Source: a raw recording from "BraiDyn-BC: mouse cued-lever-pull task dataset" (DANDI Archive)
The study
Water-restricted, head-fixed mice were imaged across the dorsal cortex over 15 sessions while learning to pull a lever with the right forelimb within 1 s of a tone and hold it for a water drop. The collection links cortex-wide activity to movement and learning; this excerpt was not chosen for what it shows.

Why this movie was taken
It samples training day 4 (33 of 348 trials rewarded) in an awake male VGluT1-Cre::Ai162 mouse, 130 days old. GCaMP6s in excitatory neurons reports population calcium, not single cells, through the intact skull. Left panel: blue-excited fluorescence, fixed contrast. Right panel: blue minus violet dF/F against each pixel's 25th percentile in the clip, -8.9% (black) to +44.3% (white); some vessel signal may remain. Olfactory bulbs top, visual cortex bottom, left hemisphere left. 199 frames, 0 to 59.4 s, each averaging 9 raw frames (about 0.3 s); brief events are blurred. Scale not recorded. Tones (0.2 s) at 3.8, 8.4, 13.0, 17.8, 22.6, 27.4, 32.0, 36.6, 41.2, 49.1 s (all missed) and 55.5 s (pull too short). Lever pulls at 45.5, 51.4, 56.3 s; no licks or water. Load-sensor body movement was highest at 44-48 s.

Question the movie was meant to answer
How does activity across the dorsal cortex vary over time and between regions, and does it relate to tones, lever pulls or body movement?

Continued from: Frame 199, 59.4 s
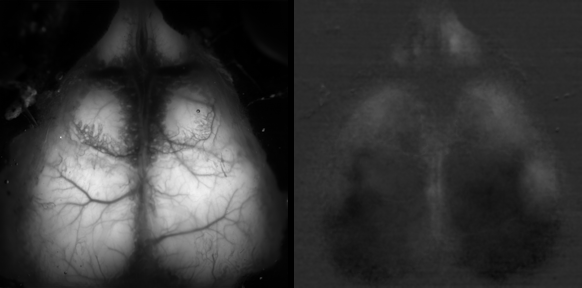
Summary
Excitatory neurons across the dorsal cortex form long-range networks, probably coordinated by callosal, corticocortical, thalamic and neuromodulatory input; GCaMP6s reports their pooled calcium. Over the minute these populations moved among a few recurring states. Medial frontal and posterolateral cortex were coactive at 0.0, 7.5, 11.1, 18.6, 30.6, 39.6 and 43.2 s, with parietal, retrosplenial and visual cortex often joining later. An anterolateral frontal-lateral somatosensory state alternated with this one (4.2, 16.2, 23.7, 59.4 s). Broad activation appeared near 25.8, 35.7, 44.7 and 51.3 s, and broad quiet near 15.0, 28.5 and 50.7 s.

Around the pulls at 45.5, 51.4 and 56.3 s, somatosensory-parietal populations became active, probably through limb movement and feedback, then frontal cortex fell quiet. The longest posterior activation accompanied the 44-48 s movement period. The olfactory bulbs rose and fell partly independently of cortex, and the left bulb followed body movement closely, compatible with sniffing. Brain displacement was too small to explain the broad rises; residual blood signal, visible on vessels from about 45 s, may still deepen some dips.

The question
The movie answers this partly. It clearly shows variation over time and between regions: the same cortex holds frontal-posterolateral activity at 0.0 s, frontal-lateral activity with visual suppression at 16.2 s, and deep frontal-lateral quiet at 50.4 s. Body movement has the strongest link. In 2 s averages the load sensor correlates with the left olfactory bulb (r = 0.79, and 0.83 without 44-48 s) and with left somatosensory cortex (r = 0.78). The cortical link here rests mostly on the 44-48 s episode (r = 0.27 without it), but left somatosensory cortex also follows load in two other sessions of this mouse (r = 0.75 and 0.82). Movement is not the whole story, since broad activity at 35.7 s came with a quiet load sensor. Pulls relate less specifically: the left lead at 51.3-51.9 s fits right-forelimb use, but the other pulls lacked it. Tones have at most a weak effect: posterolateral cortex, probably auditory, gained about 3% over the cortical average in the 0.6 s after a tone (positive for 10 of 11, with the 32.0 s rise starting before its tone), clearest at 41.4-41.7 s, and this was inconsistent in the mouse's other sessions. At 55.5 s frontal cortex rose before the auditory sites. Without rewarded trials, learning cannot be assessed.

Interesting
1. The left olfactory bulb tracks body movement, including the smaller bout at 24-28 s, yet the bulbs separate from cortex (14.7 s) and from each other, with left dominance at 26.1 s but right dominance at 59.4 s. This could reflect movement-linked sniffing with unequal nostril airflow. I am fairly confident of the pattern in this clip, but not of its cause; the link was weaker in the mouse's other sessions. Recording airflow from each nostril and briefly blocking one would test it.

2. Frontal cortex falls below baseline after all three pulls, but at delays from about 0.4 s to 2 s, and often with the posterolateral sites while the mouse is still moving (48.0, 53.1 s). It also falls without pulls (15.0, 28.5 s). It could be local inhibition, withdrawn drive or blood volume. I have moderate confidence in the pattern and low confidence in the mechanism. Imaging inhibitory neurons, alongside a calcium-insensitive fluorophore control, would help separate these.

3. Medial frontal-posterolateral coactivity recurs without tones or pulls, often with delayed posterior recruitment, but not at 43.2 s. It may be a default-mode-like state. I am confident that it recurs, less so of its function. Longer recordings with pupil and face video, plus silencing of medial frontal cortex, would test whether arousal or frontal output drives it.

